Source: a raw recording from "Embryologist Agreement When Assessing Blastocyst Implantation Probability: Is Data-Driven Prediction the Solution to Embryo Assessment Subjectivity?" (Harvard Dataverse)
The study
The deposit holds 143 time-lapse recordings, each of one human IVF embryo. Its spreadsheets show that embryologists and a model graded the videos for implantation probability, and that three embryologists also scored the embryos. The study concerns how far assessors agree and whether data-driven prediction can help. There are no treatment or control groups.

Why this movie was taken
It is one recording of the collection, not chosen for what it shows, and may be uneventful. A living embryo sits in a round culture microwell of a time-lapse incubator (EmbryoScope-type, inferred). Grey is label-free transmitted light at one focal plane, with no fluorescent marker; the large ring is the well wall. There are 444 frames, about 15 min apart, from 1.2 h to 112.1 h on the instrument's clock (zero not stated; inferred: insemination). Frame 100 = 25.9 h, 200 = 51.0 h, 300 = 76.1 h, 400 = 101.1 h. Pixel size, insemination method and culture conditions are unknown; no treatment is recorded. The compressed source was shrunk to 360 px, with corner labels blanked and no registration. Abrupt whole-field shifts of position, focus or brightness are probably instrumental. A single plane hides what lies above or below focus.

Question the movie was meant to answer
How does this embryo change in form over the recording, and when?

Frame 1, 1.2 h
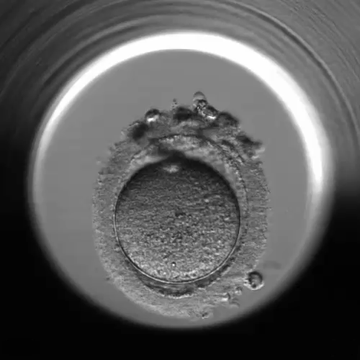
The subject is a single human egg within hours of insemination, if the clock starts there. Its cytoplasm holds the maternal RNA, proteins and mitochondria that support the first divisions, before the embryonic genome takes over, mostly around the 4- to 8-cell stage in human embryos. The zona pellucida, a glycoprotein coat, encloses the cell across a fluid-filled perivitelline space, and a few cumulus or corona cells still cling outside it. Normally sperm entry triggers calcium oscillations, completion of meiosis II and second polar body release; two pronuclei then form, and cleavage, compaction and blastocyst formation follow over about five days. The recording asks whether and when this embryo passes those steps.

For now it is one undivided cell. The ooplasm is evenly granular with one small refractile inclusion, perhaps a lipid droplet or vacuole, and no pronuclei are visible, as expected this early. The perivitelline space is widest on the side where the cell surface rises to a dark peak; material there could be a polar body or a cortical protrusion, but one plane cannot settle it. Fertilization is therefore not yet shown. The mostly stripped cumulus at this hour probably points to sperm injection (ICSI), since eggs are denuded beforehand.

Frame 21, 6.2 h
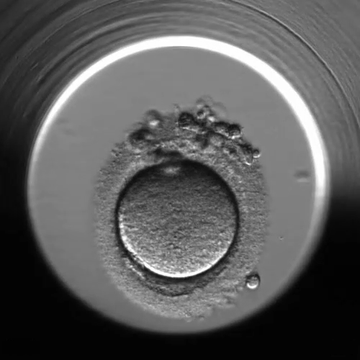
The egg probably completes meiosis II in this interval, discarding one set of maternal chromatids in a second polar body. At 3.0 h its cortex flattens slightly on the side away from the dark peak, by 3.5 h a small, lumpy body appears there in the perivitelline space, and by 3.7 h it has grown clearer and more lobed; it stays beside the egg at 4.5 h, flattens by 5.5 h and is hard to make out at 6.2 h, as focus shifts. Sperm-triggered calcium oscillations normally release the metaphase II arrest, and an actomyosin ring pinches off the polar body; in other human zygotes new second polar bodies may ruffle or fragment (PMC11989818). The timing fits activation, but a first polar body or fragment moving into view remains possible, and sperm entry is not shown.

The egg's outline also tightens, by about 5% in radius, mostly between 4.2 and 5.2 h. Shrinkage often follows activation, but the focus shifts over the same hour, so part or all of this could be optical. No pronuclei are visible yet. Outside, the cumulus cells put out clear, swelling blebs from 3.0 h, probably because these detached remnants are deteriorating.

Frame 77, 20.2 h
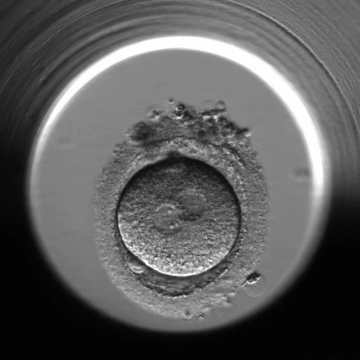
The egg is now a zygote: it builds two pronuclei, normally one maternal and one paternal, and holds them side by side near its centre. One faint rounded area emerges between about 8.5 and 9.5 h; a second is present beside it by 11.0 h, and by 15.5 to 20.2 h both have become larger and sharply bounded. Nuclear envelopes have probably formed around decondensing chromatin and grown by importing protein, while a sperm-derived microtubule aster and dynein usually draw pronuclei together. The order in which the two come into view may reflect focus as much as assembly. Small dots in the pronuclei may be nucleolar precursor bodies. DNA replication normally occurs in this phase but is invisible here.

Two pronuclei make fertilization likely, though this view cannot assign parental origin. A rounded body, clear from 17.0 h, lies where the small body appeared at 3.5 h, supporting polar body extrusion. Both pronuclei persist at 20.2 h, so the zygote has not visibly entered mitosis. Outside, a cumulus cell swells into a clear bubble by 13.2 h, consistent with membrane failure.

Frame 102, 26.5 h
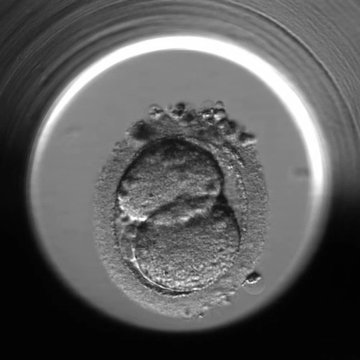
The zygote enters mitosis and completes, or nearly completes, its first cleavage, becoming a two-cell embryo. Both pronuclei remain at 23.2 h, with bright dots, probably nucleolar precursor bodies, gathered where they meet; in other human zygotes chromatin also clusters at that interface before breakdown. At 23.5 h only faint outlines are left, and by 23.7 h the pronuclei have vanished into evenly granular cytoplasm, probably because CDK1 activity dismantled their envelopes and let a spindle capture both chromosome sets. The cell stays round for about two hours, to 25.9 h, while the spindle presumably works unseen.

Cleavage is then fast. At 26.2 h the cell elongates along the oval zona's long axis, probably as the anaphase spindle lengthens and the cortex relaxes at the poles, and by 26.5 h two similar-sized blastomeres lie along that axis. An actomyosin ring presumably made the furrow, and the irregular surfaces beside the cleft suggest a cortex still settling after contraction. Small clear bodies lie at one end of the cleft; they may be cytoplasmic fragments, the displaced polar body, or both. No daughter nuclei are distinct yet, and completed abscission cannot be judged.

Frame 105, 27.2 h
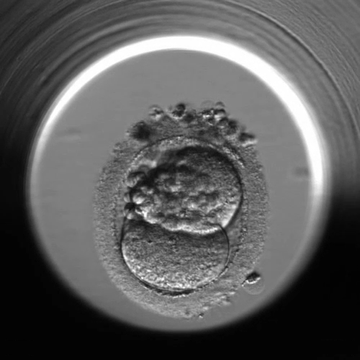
Cytokinesis gives way to an asymmetric burst of surface activity: the blastomere nearer the cumulus remnants blebs vigorously, while its sister stays smooth. At 26.7 h its surface roughens at one end of the cleft; by 27.0 h a cluster of round lobes projects there, and at 27.2 h lumps also cover much of its face. Rather than settling evenly, as I suggested earlier, the cortex has become more unruly in this one cell. Probably actomyosin tension persists after furrowing, and cytoplasmic pressure bulges the membrane where its cortical attachment is weak. Blebs can be reabsorbed or pinch off as anucleate fragments; one plane cannot tell which these are, or whether a polar body lies among them.

The blebbing cell also draws away from the zona on that side, and the two blastomeres shift against each other as they round up. Their boundary is now a sharp, continuous contact, supporting a two-cell embryo, though abscission and daughter nuclei remain unresolved.

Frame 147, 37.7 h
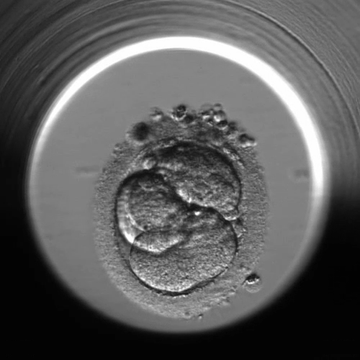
The embryo spends nearly eleven hours as two cells, then becomes a probable three-cell embryo when the formerly blebbing blastomere divides before its sister. Its large blebs subside by 27.7 to 28.0 h, but from 28.5 h a cluster of lobes shows on its opposite flank, either new blebs or bodies carried round as the cell rolls. Much of the bulged membrane was probably reabsorbed as the cortex reattached, though some small bodies persist and may be fragments or a polar body. The smooth sister has its own brief unrest: at 29.7 to 30.0 h one side pulls sharply off the zona beneath a clear lobe, and by 30.5 h the lobe is gone and the cell is rounder, as if its cortical tension had risen.

From 30.7 to 37.0 h both cells change little. No nuclei are distinct, but the pause is long enough for interphase with DNA replication, and similar timing is usual in human embryos. That makes a full cycle likelier than an abrupt direct cleavage. By 37.2 h a cleft splits the cell nearer the cumulus into two similar-sized daughters, and by 37.7 h it is a deep oblique furrow with small bodies at both ends. The sister widens and bends around them but shows no clear furrow; it may be entering mitosis or simply being squeezed.

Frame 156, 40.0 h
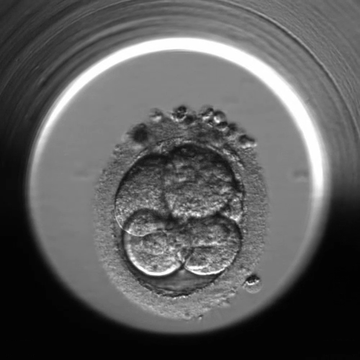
The embryo reaches four cells as the remaining blastomere of the two-cell stage divides, about an hour after its sister. That supports mitosis over simple squeezing as the reason it widened at 37.7 h. A furrow first opens at 38.0 h, with a notch at the outer edge and a boundary between two masses. It then partly fills at 38.3 to 38.5 h as the smooth surface turns ruffled and lobed, and by 38.8 h a clear cleft separates two daughters, with small lobes at its outer end. The furrow may have slackened briefly before closing, or the two halves may have been pressed together. So this cell, smooth just after the first cleavage, now blebs too; vigorous cortical activity probably accompanies cytokinesis here rather than marking one abnormal lineage.

Recovery is quick: by 39.3 h both daughters are round and smooth, and the lobes at the outer end are no longer distinct. Most were probably retracted as the cortex reattached, though some may have moved out of focus. Small bodies persist beside the older pair, probably fragments.

The daughters draw away from the zona, opening perivitelline space on that side. Faint rounded outlines in one at 39.8 to 40.0 h could be a re-forming nucleus, a small body lying over it, or overlapping cell surfaces.

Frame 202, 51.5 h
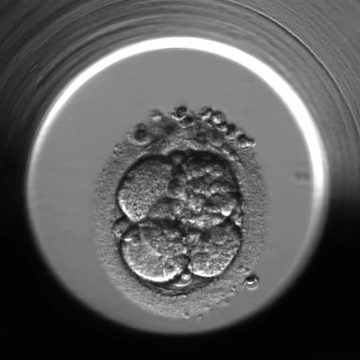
The embryo holds at about four cells for most of these eleven hours, probably spending them in the next interphase, copying DNA and beginning to switch on its own genome, neither of which is visible here. From 40.0 to 47.8 h its large blastomeres keep their arrangement but shift and press against each other. The rounded outline seen in one younger cell at 40.0 h drifts across it to the cell's edge by about 44 h, so it is more likely a bleb or fragment lying over the cell than its nucleus. A faint rounded area in the smooth cell of the older pair at 45.8 h may be a nucleus.

The surfaces become busier late. The other cell of the older pair, coarsely lumpy from 42.0 h, is cobbled with distinct round lobes by 51.5 h, while its sister stays smooth. Since this embryo blebbed around earlier cleavages, that cell may be starting to divide, but fragments lying over it could look the same. Small bodies also appear at the side between the two pairs by 46.5 h and in the cleft between the younger cells from 49.5 to 50.3 h, probably blebs or fragments.

Curved outlines crossing one younger cell, clear at 49.5 h, could be overlapping membranes or a new furrow, so a fifth cell is not established.

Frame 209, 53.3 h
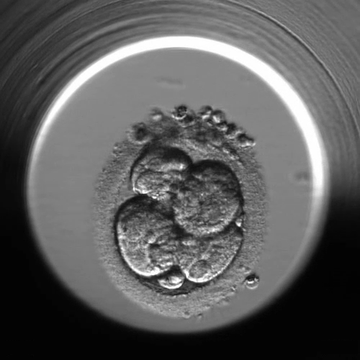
The embryo probably starts its third round of cleavage, led by the smooth upper cell rather than its lumpy sister, as I had suspected. The smooth cell stays broad and granular to 53.0 h, lengthening slightly. By 53.3 h a deep notch opens where its outer flank was, leaving a smaller, ruffled cell beneath the cumulus and a rounded mass below. A contractile actomyosin ring could cut that furrow within one 15-minute gap, and the ruffling matches the cortical unrest at earlier cleavages. The lower mass overlaps a younger cell, so five cells are likely but not certain; sudden rearrangement of neighbours could look similar.

The lumpy sister rounds up more gradually from 52.3 h, presses into its neighbour and loses most of its lobes by 53.3 h. Reabsorbed blebs and rising cortical tension, perhaps mitotic rounding, would explain this, though overlying fragments may have shifted. It shows no clear furrow.

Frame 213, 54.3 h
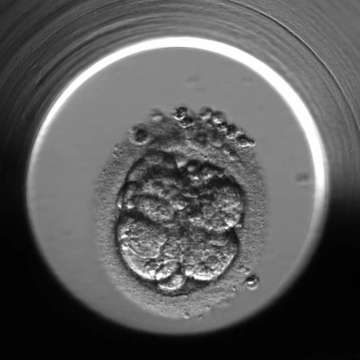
The smooth upper cell's division now looks real, so the embryo probably has five cells. The notch between its daughters partly fills at 53.5 h, as if the furrow briefly relaxed or the two masses pressed back together. By 53.8 to 54.0 h the lower mass has rounded into a granular blastomere with a sharp, continuous edge where it lies over a younger cell. A blastomere that rounds up like this probably has its own tensed cortex, which makes mere rearrangement less likely. Its sister stays irregular beneath the cumulus, with lobes at the cleft, which may be blebs or new fragments.

The formerly lumpy cell becomes restless in turn. Its surface grows coarsely lobed from 53.5 h, and by 54.3 h dark-edged blebs crowd its cumulus side, with a creased zone below. This resembles the unrest around earlier cleavages and probably marks mitosis or early cytokinesis, but overlapping lobes hide any complete furrow. A sixth cell is therefore not established, and neither younger cell clearly divides.

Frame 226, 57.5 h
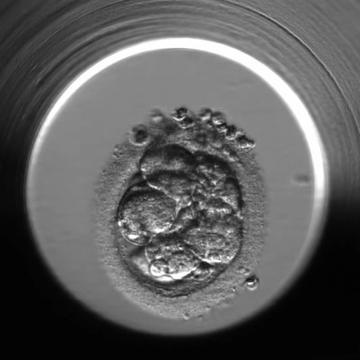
The embryo settles after its recent divisions, then its blastomeres rearrange abruptly inside the zona. Until 57.0 h the change is slow. The restless upper cell loses its crowded dark-edged blebs and resolves into several rounded, granular compartments, probably daughters mixed with fragments. That favours a completed division and six or more cells, but overlap prevents a firm count. Small bodies at the side and in the lower cleft last for hours, so they are more likely fragments than transient blebs.

Between 57.0 and 57.5 h a large, smooth, rounded blastomere comes to dominate the side opposite the restless cell. The lowest cells draw away from the zona there, opening perivitelline space, and the side fragment is no longer distinct. The zona and cumulus stay put, so the cells themselves moved. One younger blastomere may be rounding for mitosis as its cortex stiffens, pushing neighbours aside; released contacts letting the cluster roll could look the same. No new furrow is clear.

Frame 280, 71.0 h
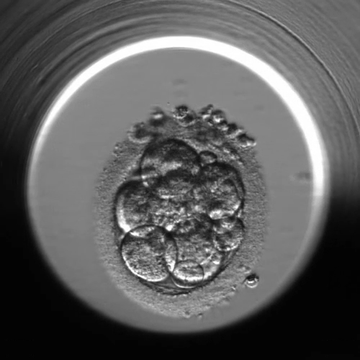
The embryo finishes most of its third round of cleavage, reaching roughly eight cells, then settles into a long pause. The large smooth blastomere at 57.5 h probably was rounding for mitosis: within half an hour, by 58.0 h, a cleft cuts it into an outer rounded cell against the zona and an inner mass beside it, the spacing expected of a furrow. The rounded cell below them was already separate at 57.5 h and itself rounds up by about 59.8 h, so it is a neighbour rather than a daughter, though rolling cells make these lineages uncertain. Between 62.0 and 63.5 h the broad lower cell on the opposite side gives way to a compact round blastomere with a smaller, lobed mass beside it, suggesting another, perhaps unequal, division. Overlap still prevents an exact count.

From 64.3 to 71.0 h the arrangement barely changes, consistent with interphase. The lobed region near the cumulus becomes smoother, probably as cortical blebs are reabsorbed or fragments shift, while a small round body overlapping the lowest cell persists and is probably a fragment. Blastomere borders remain sharp and convex, so compaction has not visibly begun. In other human embryos, E-cadherin adhesion and actomyosin tension later flatten these contacts, commonly during day 4.

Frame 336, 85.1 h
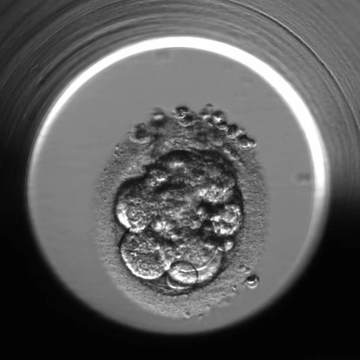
The embryo leaves its long pause and begins to compact, unevenly: blastomeres nearest the cumulus remnants pull together first. Until 75.8 h most cells remain rounded, although smaller lobes appear among the central cells by 78.1 to 80.3 h, perhaps from fourth-round divisions, blebs or fragments; overlap prevents a count. The change quickens after 80.3 h. The dome-shaped upper blastomere draws inward by 82.8 h, and by 85.1 h it shares a nearly continuous outline with its neighbours, opening perivitelline space beneath the cumulus.

E-cadherin probably holds these contacts while actomyosin tension at the free surfaces enlarges them; in other human embryos, contractility drives compaction at a similar age. Blurred internal borders alone could reflect focus, but the inward movement of the outer edge supports real tightening.

Compaction is incomplete. The rounded lower blastomere opposite the cumulus keeps a deep notch, clefts surround a lobed cell on the flank, and the small round body remains outside, supporting its identity as a fragment.

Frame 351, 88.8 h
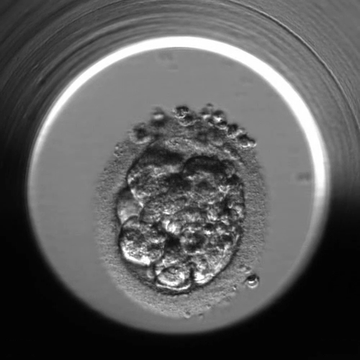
The embryo reverses its early tightening and probably enters a burst of fourth-round divisions, so the tightening of 85.1 h was transient. The loosening starts early: at 85.6 h the cells shift abruptly, one flank blastomere stands out round behind a new cleft, and the large cell opposite the cumulus broadens. After a calmer hour with the upper mass still drawn in, a distinct rounded cell appears within it by 87.1 to 87.3 h, and the lobed flank cell breaks into smaller lobes. By 88.3 h upper cells push back into the perivitelline space beneath the cumulus, and by 88.8 h they form two separate domes.

Below, the two large smooth blastomeres last until about 88.3 h. By 88.8 h one is smaller and the other's place is taken by several lobes split by clefts, probably daughters mixed with blebs. Mitotic rounding stiffens the cortex and can loosen cadherin contacts, which would explain division and decompaction together; rolling neighbours could contribute. Granular lobes now surround the small round body, so it is harder to track as a separate fragment. Overlap prevents a count.

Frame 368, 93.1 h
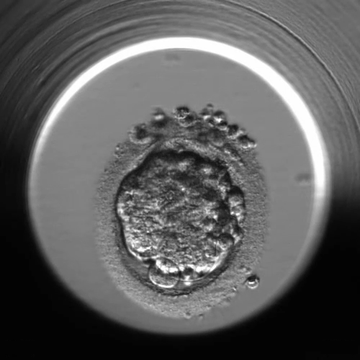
The embryo now compacts in earnest, becoming a morula within about four hours. Tightening again starts near the cumulus: by 90.3 h the two upper domes have merged into one mass, while three lower blastomeres stay round and cleft. These then flatten against the mass from 90.8 h, and by 93.1 h their borders are largely lost within a nearly continuous outline. The whole cluster draws in, widening the perivitelline space at both ends, which focus alone would not explain. Probably the fourth-round divisions ended, letting cadherin contacts re-form while actomyosin tension at the free surfaces zipped cells together. The 88.8 h loosening thus looks like a temporary mitotic interruption.

One flank cell rounds up at 91.6 h and is drawn back by 93.1 h, perhaps after dividing. Compaction is not total: small lobes remain along that flank, and a clear, rounded body sits outside the pole opposite the cumulus. These are probably fragments or excluded cells. No blastocoel is visible yet.

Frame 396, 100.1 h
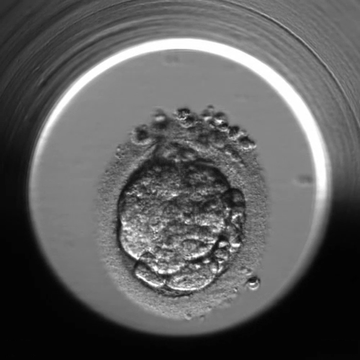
The morula consolidates, fusing most cells into one smooth mass while leaving others outside it. Compaction stays dynamic: at 95.3 h a cell on the flank opposite the small lobes bulges from the mass, by 96.6 h two rounded bodies sit there, and by 97.8 h the outline has closed over them. This is probably a division, with mitotic rounding loosening cadherin contacts that the daughters then rebuild, although a brief local decompaction could look similar.

At the pole opposite the cumulus, a broader body joins the clear one. At 93.3 h it is a thin crescent along the edge of the mass, and over the next hour or so it thickens as a cleft deepens between them, as if it were left behind while its neighbours tightened, or were swelling outward. Both bodies then flatten against the zona, with lumps and small lobes strung along the flank. Their persistence outside supports excluded blastomeres or fragments; in other human embryos, cells that fail to join the compacting morula can carry chromosome losses from abnormal cleavages (PMC5575028), which cannot be judged here. Textured material also appears beneath the cumulus at 100.1 h, perhaps another excluded body or a change in focus.

Curved outlines within the mass do not establish a cavity, and the mass has not clearly expanded, so blastocoel formation is not yet shown.

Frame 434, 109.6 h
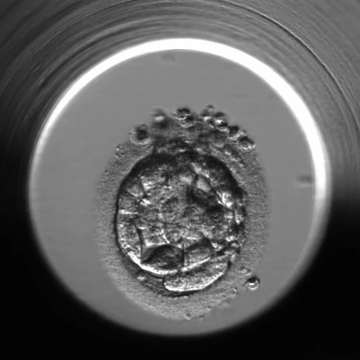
The embryo starts to become a blastocyst, after one more loosening. By 101.6 h domes bulge toward the cumulus and clefts reopen around the mass, which is smooth again by 104.8 h; another division round probably weakened cadherin contacts briefly. The textured material at 100.1 h was therefore probably part of this embryo surface, not another excluded body.

Cavitation follows. Rounded outlines appear inside by 106.3 h, and by 108.1 h a rim of cells surrounds the centre, with a dark, sharp-edged pocket just inside the rim opposite the cumulus. By 109.6 h the mass has widened against the zona, with straight, polygonal borders and angular spaces inside, as expected if fluid pressure stretches an outer epithelium. In other mammalian embryos, Na+/K+-ATPase draws in water while tight junctions seal it in. Fluid may still lie in several pockets, and no inner cell mass is distinct.

The large excluded body stays outside, squeezed into a crescent. Its smaller neighbour is still visible at 105.6 h but flattens into a thin sliver as the mass presses outward; by 106.6 h it is no longer clear as a separate body, though a clear sliver and a small bright remnant in the same place to 109.3 h may belong to it.

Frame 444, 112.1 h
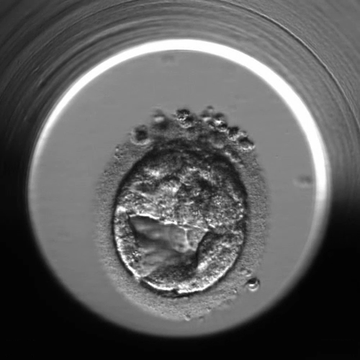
The embryo gathers its fluid into one blastocoel and ends the recording as an early blastocyst. At 109.6 h, angular pockets are scattered among its cells. The pocket opposite the cumulus enlarges slowly to 110.8 h, then opens quickly, and by 111.3 h a sharp edge separates it from the cell mass. It keeps widening to 112.1 h as the other gaps become indistinct. Smaller pockets probably drained or merged into it, as microlumens do in mouse embryos, while ion pumping drew in more water.

The cells now lie mostly toward the cumulus, with a granular wall, probably trophectoderm, around the cavity. The thick mass may contain the inner cell mass, but this view cannot separate it from overlying trophectoderm. The cavity is still angular and the zona not clearly thinned, so full expansion is not shown.

The wall presses into the space around the excluded crescent, which becomes nearly continuous with it from 111.6 h. A small notch remains, so the crescent is probably flattened against the wall; incorporation is unproven.

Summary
A fertilized human egg divides without growing, running first on maternal stores and later on its own genome, until its cells adhere, seal an outer epithelium and pump in fluid. This egg probably released a second polar body around 3.5 h and showed two pronuclei from 11.0 to 23.2 h, which vanished by 23.7 h. It elongated at 26.2 h and cleaved to two cells by 26.5 h, three by 37.2 h and four between 38.0 and 38.8 h, probably five by 54.3 h and roughly eight by 64 h. The cortex often blebbed around these divisions and then smoothed, probably as actomyosin tension rose and fell.

After a quiet interphase, blastomeres began tightening by 85.1 h, loosened from 85.6 to 88.8 h, probably while dividing, and formed a morula by 93.1 h. Another loosening at 101.6 h had reversed by 104.8 h. Fluid spaces appeared between 106.3 and 109.6 h, and one cavity dominated from 111.3 h. The embryo ended at 112.1 h as an early blastocyst, with cells thickest toward the cumulus remnants.

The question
The movie answers this partly: it shows the sequence of forms clearly, but not every cell count or cell fate. The one-cell stage (from 1.2 h), two pronuclei (11.0 to 23.2 h), two cells (26.5 to 37.0 h), four cells (39.3 h), morula (93.1 h) and early blastocyst (111.3 to 112.1 h) are well supported. Times are good to about 15 minutes for pronuclear loss and abrupt cleavages, but only to hours for compaction and cavitation, and they assume the clock starts at insemination. Overlap in one plane hides exact counts beyond four cells, and no inner cell mass can be separated from trophectoderm. The movie does not show full expansion, hatching or implantation.

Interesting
1. The blastomere nearer the cumulus blebbed strongly after the first cleavage (27.2 h) while its sister stayed smooth; the sister put out one brief lobe at 30.0 h and ruffled at its own division. Weak membrane–cortex attachment or high contractility could explain this. The blebbing is clear, its cause a guess. Live imaging of membrane, actin and phospho-ERM in donated embryos could test it and show whether blebs become fragments.

2. Tightening reversed by 88.8 h and again at 101.6 h. Mitotic rounding may weaken cadherin contacts faster than compaction can hold them. The reversals are fairly certain, the mitotic link moderately so. Live DNA and membrane labelling, with three-dimensional tracking, would show whether loosening cells are dividing.

3. A large body left outside the morula (from 93.3 h) became a crescent almost continuous with the blastocyst wall by 111.6 h. It could be a fragment, or a blastomere excluded for abnormal chromosomes or poor adhesion; cells that stayed outside other human morulae showed chromosome losses (PMC5575028). Exclusion is well supported, but identity and later incorporation are not. Nuclear staining, junction markers and sequencing of the body and the embryo could separate these.

